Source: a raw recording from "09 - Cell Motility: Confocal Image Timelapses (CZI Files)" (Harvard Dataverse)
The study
Live cells with a constitutive red reporter were imaged hourly in hydrogels (3D culture inferred) under three conditions: Control, Stiff and CondMed (names inferred to mean untreated, gel stiffening and conditioned medium). Each has three gels with three fields per gel, in four sessions. Species, cell type and gel composition are not stated.

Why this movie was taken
It is one of many recordings collected for cell tracking, not chosen for an event. It shows CondMed, gel 1, field 1, first session. Left, grey: red reporter, maximum projection of 27 confocal planes (nominal step 5.67 µm). Right: the same signal in red over brightfield (grey, middle plane only), used by the authors to track gel drift. Both panels show the same 639 µm field, 1.07 µm/pixel. 11 frames, 1 h apart, labelled hours 2-12; what hour 0 marks, and treatment timing and dose, are unknown. Contrast is fixed, with the brightest parts saturated. Drift in xy and focus is uncorrected: whole-field motion is gel or stage drift, and cells may brighten or fade by changing depth. Brightfield also shows objects outside the imaged depth, so lack of red does not mean lack of reporter. Large round outlines are unidentified.

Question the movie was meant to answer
Do the cells move or change shape over these hours, once drift of the gel is taken into account?

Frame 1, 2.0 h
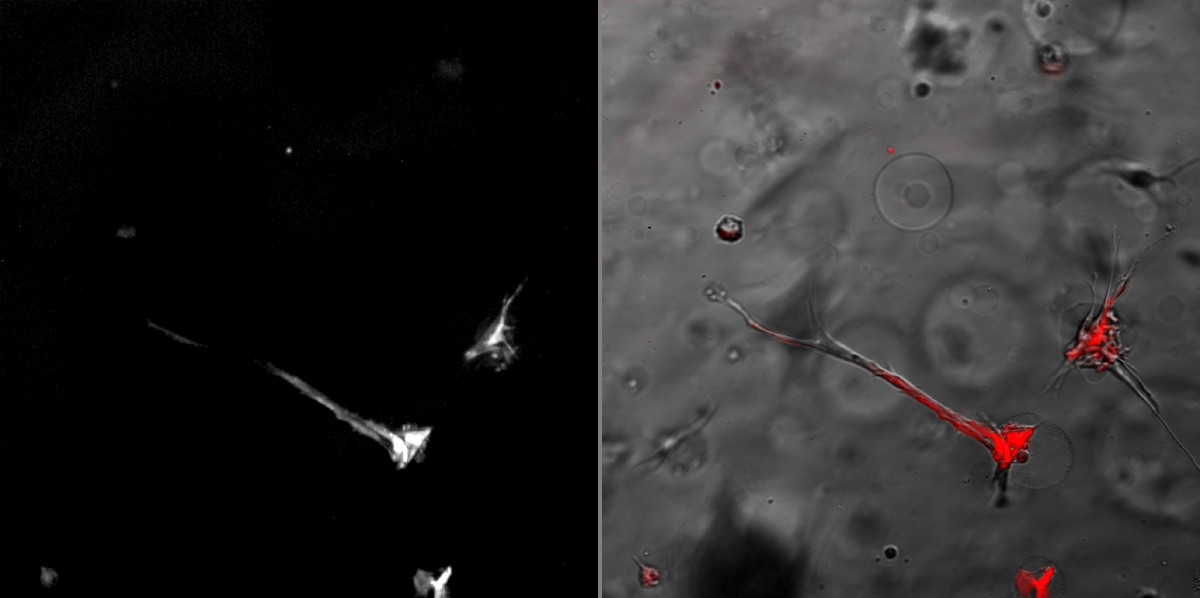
Cells embedded in a soft hydrogel, probably in 3D, must push or cut their way through the surrounding network. In other 3D cultures, spread cells extend actin-based protrusions that persistent microtubules help maintain [PMC6158345], and fibroblasts in synthetic gels move by elongating, attaching, translocating the body and releasing the rear [PMC3857815]. Matrix degradability, adhesion and stiffness set how easily this happens. Conditioned medium presumably adds factors secreted by other cells, and the recording tests whether these cells migrate or remodel over hours. The constitutive reporter marks cell volume and shape rather than any signalling state.

At 2 h several cells are already spread, so they have engaged the gel before filming began. The brightest has a compact, angular body and a process reaching roughly 300 µm or more; brightfield shows it continuing past the dimmer reporter stretch, with a side branch, and ending within a few µm of a separate granular cluster about 20 µm across. It could be one very elongated cell or two cells aligned end to end. Its neighbour is stellate, sending thin processes in several directions, which suggests no single dominant polarity. Small rounded cells with weak reporter have not spread, or are perhaps dying. One frame cannot show whether any protrusion is advancing, retracting or simply anchored.

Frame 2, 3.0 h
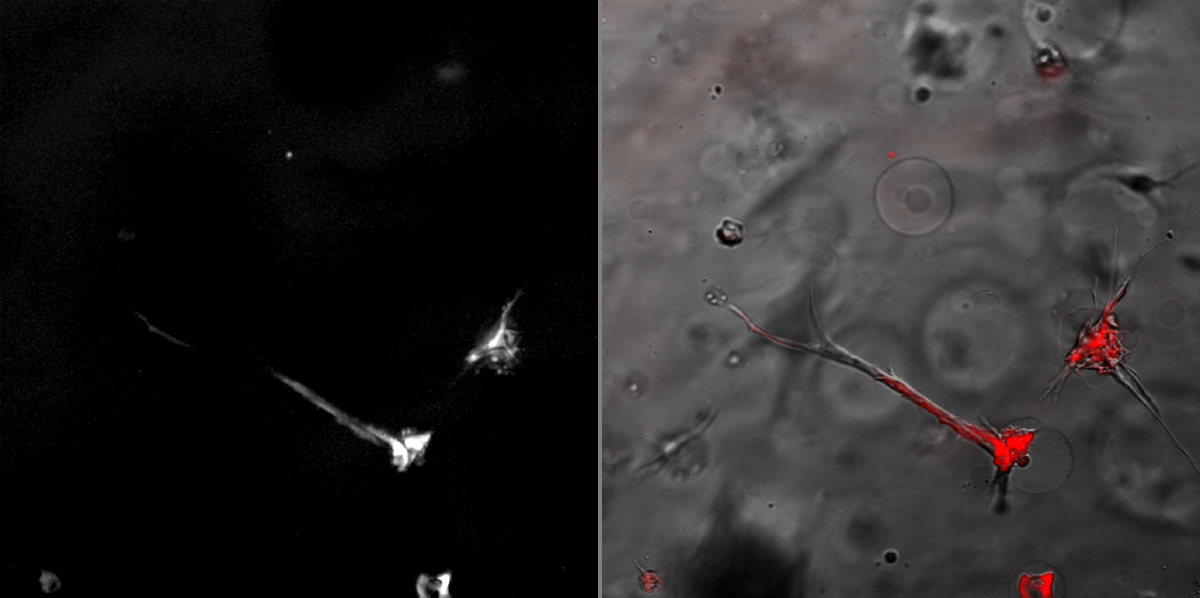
Over this hour the spread cells mostly hold their place, keeping their grip on the gel without detectable body translocation. The bright cell and its stellate neighbour both shift about 4 µm, but the gel's round outline and the isolated bright speck shift by a similar amount the same way, so this is drift.

The long process has not clearly grown or withdrawn. Its far reporter-positive stretch reaches slightly further outward while the nearer stretch ends closer to the body, yet brightfield keeps the shaft and side branch in place, and the tip still ends within a few µm of the granular cluster. A tilt or depth change probably explains this, and also why a rounded cell loses its reporter while still visible in brightfield.

The stellate cell's fine ribs and a faint process toward the bright cell show more clearly in the reporter; brightfield already held that process, so new outgrowth is not required. The cell cut by the field edge changes outline more, possibly through real remodelling, but drift and depth confound it.

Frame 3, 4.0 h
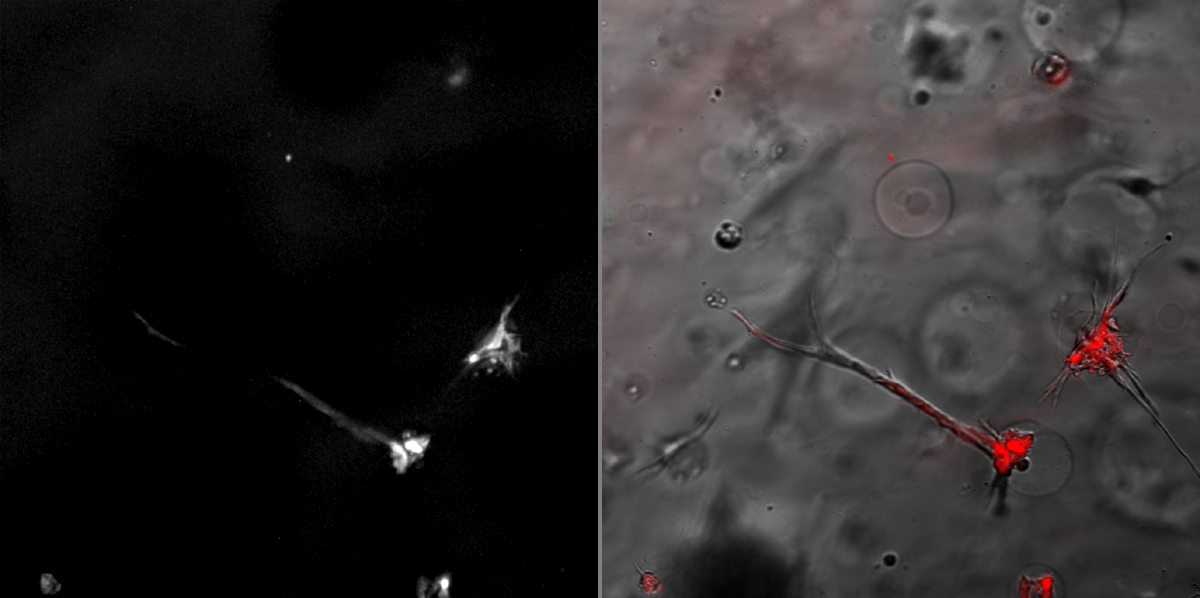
The spread cell bodies stay anchored for another hour, with no migration beyond the gel's drift: the round gel outline, the isolated speck, the bright cell and its stellate neighbour all shift about 2-3 µm together. Sustained grip without release of the rear would produce this, though adhesion itself is not visible.

The far end of the bright cell's long process may have begun to draw in. In brightfield its tip lies about 4 µm closer to a small bump on its own shaft, and the gap to the granular cluster opens to about 8 µm. Actomyosin tension on a weakly anchored tip could do this, although the tip is not in sharp focus. The course and side branch persist. The reporter dims along the shaft, but the inner stretch still ends at nearly the same place, so the shaft itself has not retracted. The cell at the field edge also dims, while a rounded cell near the top brightens; such opposite changes fit a tilt or depth shift better than altered reporter expression.

The stellate cell keeps its main arms, while the fine ribs on its side facing away from the bright cell look rearranged. This may be local actin-driven remodelling around fixed anchors, or a different projection through depth.

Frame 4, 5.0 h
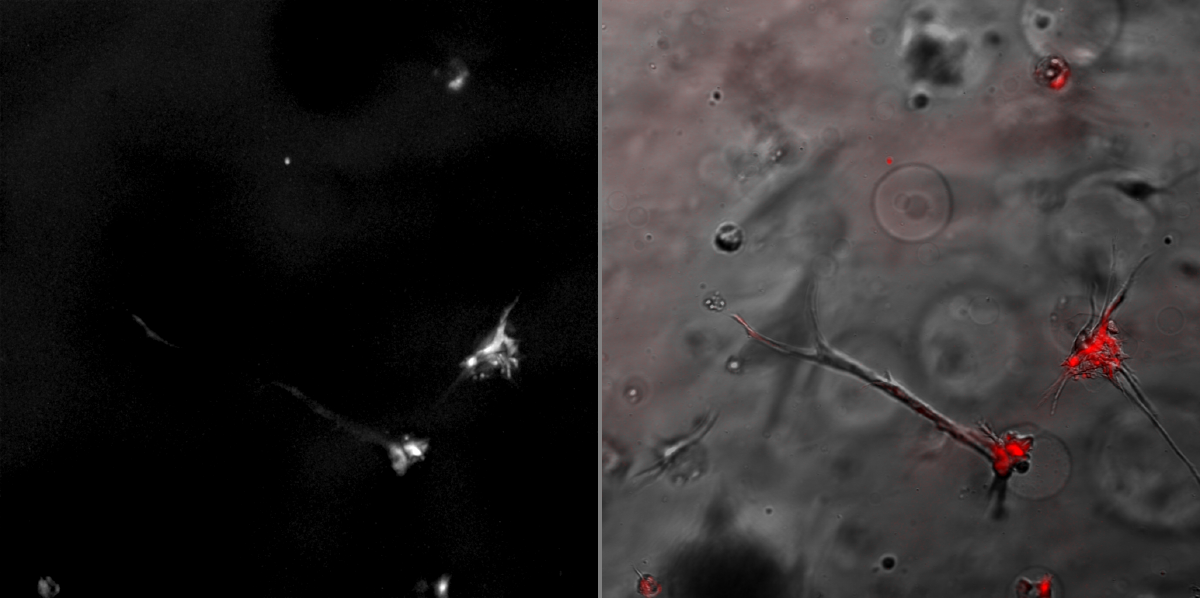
The spread cell bodies remain anchored: the bright and stellate cells shift about 3 µm with the speck and gel outline, so there is still no resolvable migration.

The tip of the bright cell's long process now stands clear of the granular cluster, about 3 µm nearer to the bump on its own shaft than an hour ago, with a faint thread in the gap. A tip giving way under tension can leave such a strand, so slow withdrawal is becoming more likely. Its shaft dims in the reporter, yet keeps its course and inner endpoint, while the stellate cell's ribs and faint process toward its neighbour become clearer, which favours a tilt or depth shift for the brightness changes.

The stellate cell offers another candidate. Its upper arm reached a small dark body at 4 h; brightfield now loses it roughly 20 µm short, while that body moves only with drift. The arm may have released and retracted, but brightfield is one plane and a thin tip could simply have left focus. The cell at the field edge loses area partly because drift carries it out of view.

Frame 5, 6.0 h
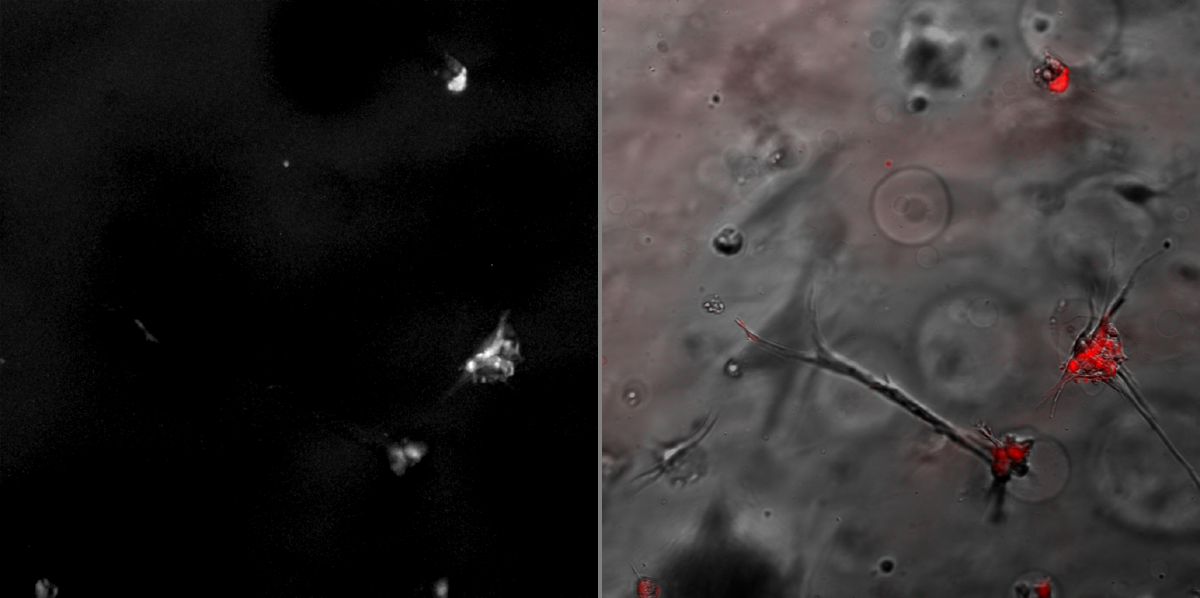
The bright cell's long process draws in its far end while the cell bodies keep their hold. In brightfield its tip lies about 6 µm nearer to the bump on its own shaft than an hour ago, the largest step so far, and the reporter at the tip ends about 4 µm further in. A fine thread spans the widened gap to the granular cluster. Elsewhere, retraction fibres are left where protrusions pull back [PMC11081009]; this thread could be one, with actomyosin tension pulling on a weak anchor. The rest of the process keeps its course and side branch.

Both bodies move only about 3 µm, together with the speck and round gel outline, so there is no net migration. The shaft reporter almost vanishes and the bright cell dims and blurs, which a depth shift could explain.

The stellate cell's upper arm again reaches the small dark body in brightfield, so the release suggested at 5 h now looks more like a thin tip leaving and re-entering focus. The ribs on the lower side of its body look more looped, through local actin remodelling or projection.

The rounded cell near the top brightens and appears less smoothly round. It could be starting to spread or bleb, but depth confounds this too.

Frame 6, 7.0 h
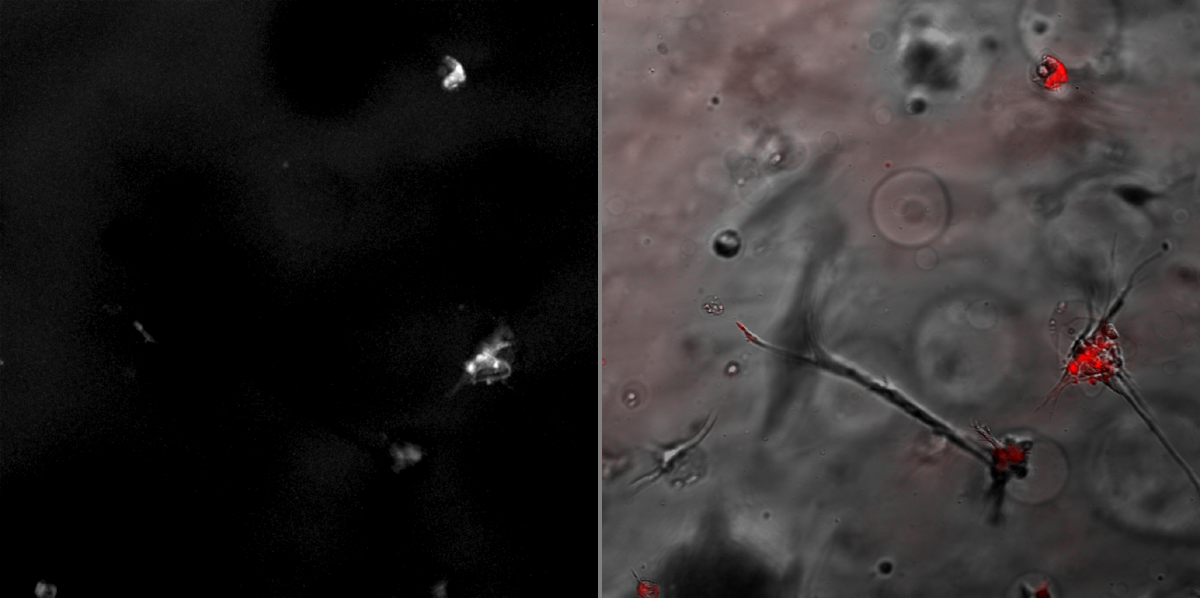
The rounded cell near the top is now the best candidate for real reshaping of a cell body. Its reporter changes from a compact patch on one side to a crescent around a dark interior, and its centre moves roughly 6-9 µm against the drift. Cortical contraction or blebbing could redistribute cytoplasm this way, perhaps around a vacuole, though rotation or tilt could too. It extends no clear protrusion, which weakens the earlier suggestion that it was starting to spread.

The spread cells remain anchored through a fifth hour: both bodies move about 1.5-2 µm with the round gel outline, leaving no resolvable migration. The long process draws in its tip by only about 2 µm more, so its withdrawal is slowing; over five hours the stretch beyond the bump has shortened by about 15 µm. The thread to the granular cluster remains, and the cluster now shows faint signal in the reporter channel, so it may be cell-derived, although autofluorescence could look the same.

The side branch blurs in brightfield as the bright cell's reporter dims further and the isolated speck fades, which fits a continuing depth shift. The stellate cell's lower ribs form a more elongated loop while its main arms persist, possibly local remodelling around fixed anchors.

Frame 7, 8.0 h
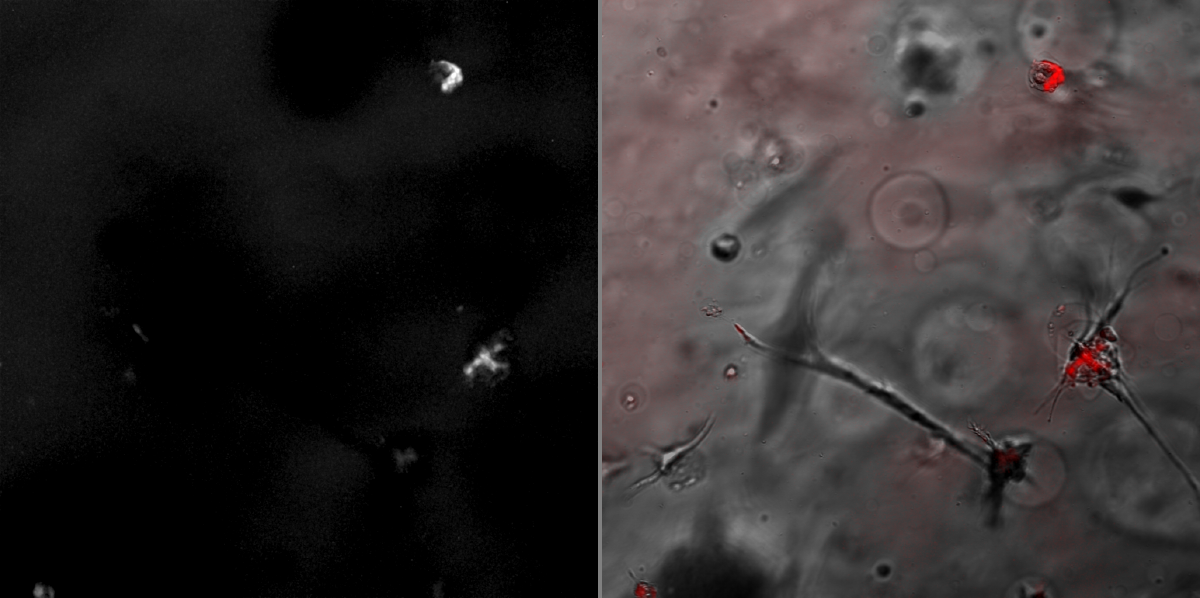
The spread cells keep their hold for a sixth hour: both bodies move about 3 µm with the round gel outline, so no migration stands out from drift. A spindle-shaped cell near the field edge, without detectable reporter, also keeps its body and both arms as it comes into sharper focus, so this immobility is not limited to reporter-bright cells.

The bright cell may be putting out a new process. In brightfield a short, blurred dark spike, roughly 15 µm long, points from its body across the neighbouring round outline, where none was seen an hour ago. Actin-driven extension would fit the speed, but a spike at another depth could also have come into view.

The withdrawal of the long process pauses: its tip stays the same distance from the granular cluster and from the bump on its own shaft, and the fine thread still spans the gap. This could be a filopodium or a retraction fibre.

The stellate cell's looped lower ribs fade, but its main arms persist and the fine processes pointing down look sharper in brightfield. A depth shift fits better than collapse, weakening the earlier case for remodelling. The rounded cell near the top keeps its crescent and moves roughly with drift, so its displacement at 7 h was not sustained migration.

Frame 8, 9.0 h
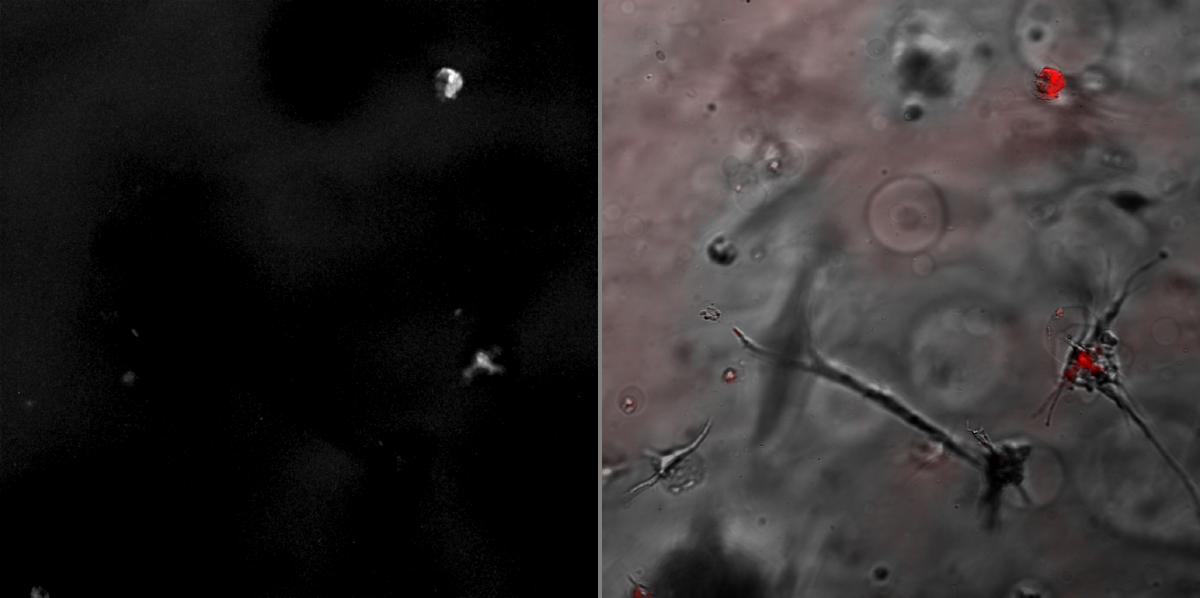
The bright cell's new spike lengthens while its body stays put. In brightfield it now crosses the neighbouring round outline as a dark, straight process about 25 µm long, roughly 10 µm longer than at 8 h and at a different angle. This is the best candidate so far for active protrusion, probably actin-driven, though it is out of focus and carries no visible reporter.

The spread cells otherwise keep their anchorage: the bodies move about 3-5 µm, in step with the round gel outline. The cell that was brightest at 2 h now has almost no reporter, yet its dark body and long shaft persist in brightfield. Rapid loss of fluorescent protein from an intact cell is unlikely, so its body has probably left the imaged depth, although leakage or bleaching cannot be excluded. The stellate cell's reporter shrinks to its core while its arms remain, again arguing against collapse.

The rounded cell near the top curls its crescent further round, giving a lumpier outline, but the dark notch inside persists. This fits cytoplasm wrapped around a vacuole, slowly reshaping or rotating. It still extends no protrusion. The thread between the long process's tip and the granular cluster is still faintly present, and the tip neither advances nor withdraws.

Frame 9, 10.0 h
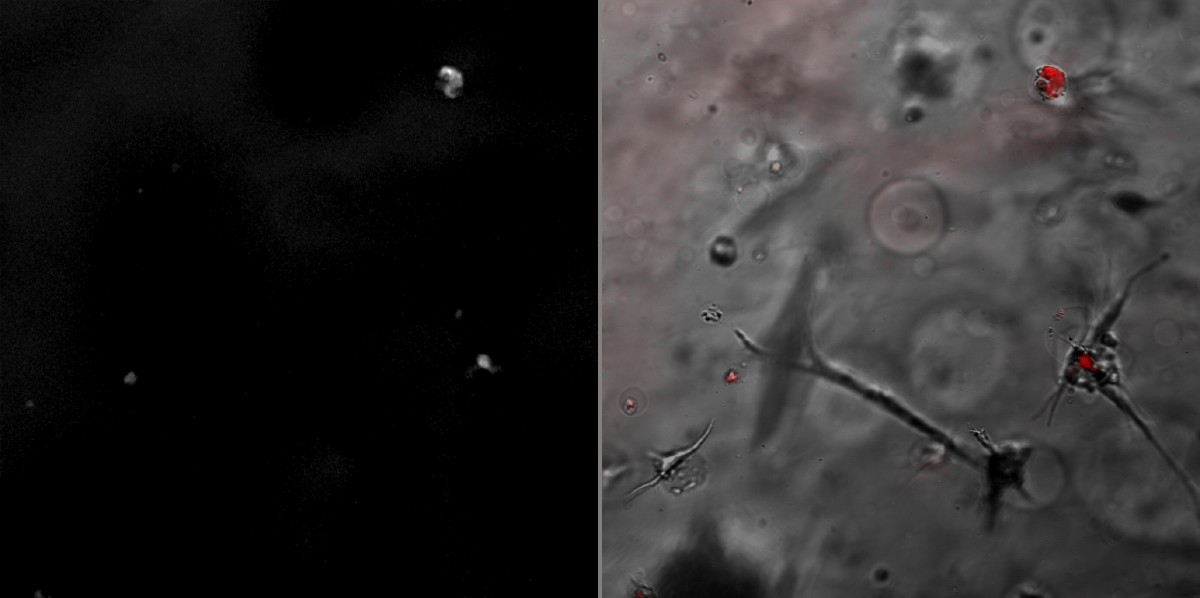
The spread cells stay anchored through an eighth hour: the bodies of the stellate cell, the spindle cell and the cell that was brightest at 2 h move only about 1-3 µm, no more than the round gel outline, and none advances past its own arms. The long process also keeps its course, side branch and tip position. The spike across the round outline persists at about the same length, so the protrusion has stopped growing and may have found an anchor.

The stellate cell's reporter shrinks further to a compact core, while its upper and lower arms persist in brightfield. A beaded side process on its upper left, only partly visible at 8-9 h, can now be followed to a beaded body on the rim of the round outline around the cell; it is more likely entering focus than newly grown. Meanwhile a dim rounded cell on the far side of the gel gains reporter, so a depth shift still fits better than cell-wide loss.

The rounded cell near the top keeps its dark notch, where brightfield shows a small round outline, possibly a vacuole or bleb, and a second notch opens on its opposite side. The cell stays in place and extends no clear protrusion, so this is shape fluctuation or rotation, not migration.

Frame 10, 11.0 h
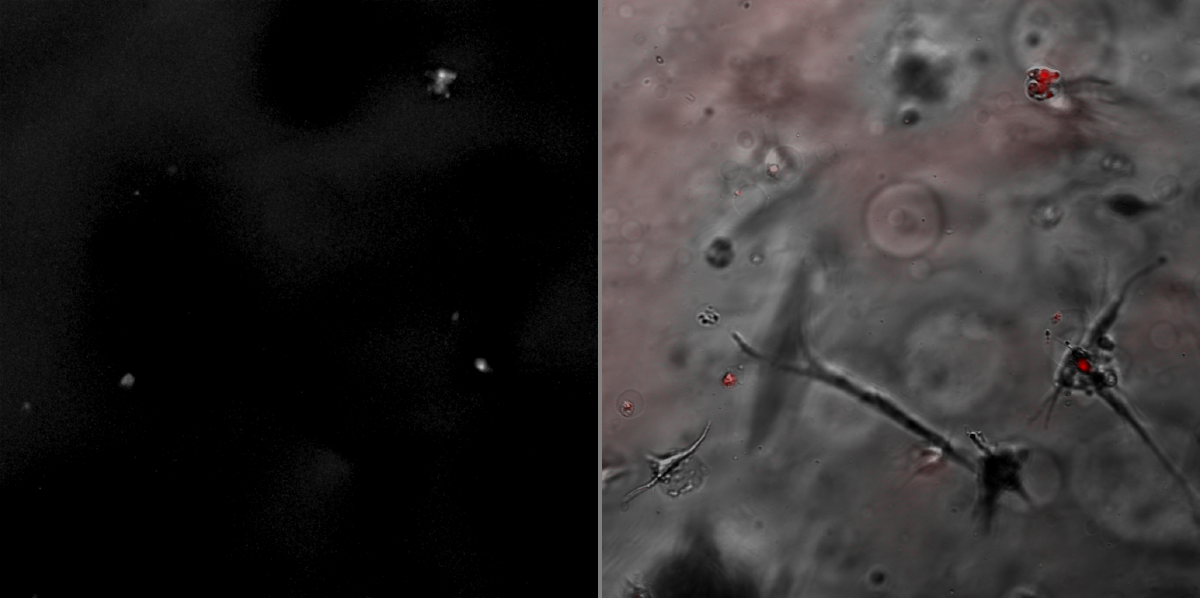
The rounded cell near the top shows the strongest reshaping so far. Its reporter changes from a notched disc to an irregular, lobed mass with small knobs, and brightfield shows a more angular body containing several round outlines. Cortical actomyosin contraction that squeezes out blebs could do this, as could vacuole growth or the early fragmentation of a dying cell; one hourly step cannot separate these. Rotation alone now explains it less well, because the reporter and the brightfield body both lie about 5-6 µm from where drift alone would have carried them. That is a fraction of the cell's width, so a lopsided shape change could account for it without migration. Its reporter also dims, so a change of depth contributes.

The spread cells remain anchored: both bodies and the long process move about 4-5 µm, in step with the round gel outline. The spike across the neighbouring round outline holds its length for another hour. The stellate cell's reporter core tightens again while its main arms persist, and its beaded side process becomes less continuous in brightfield, consistent with a focus change.

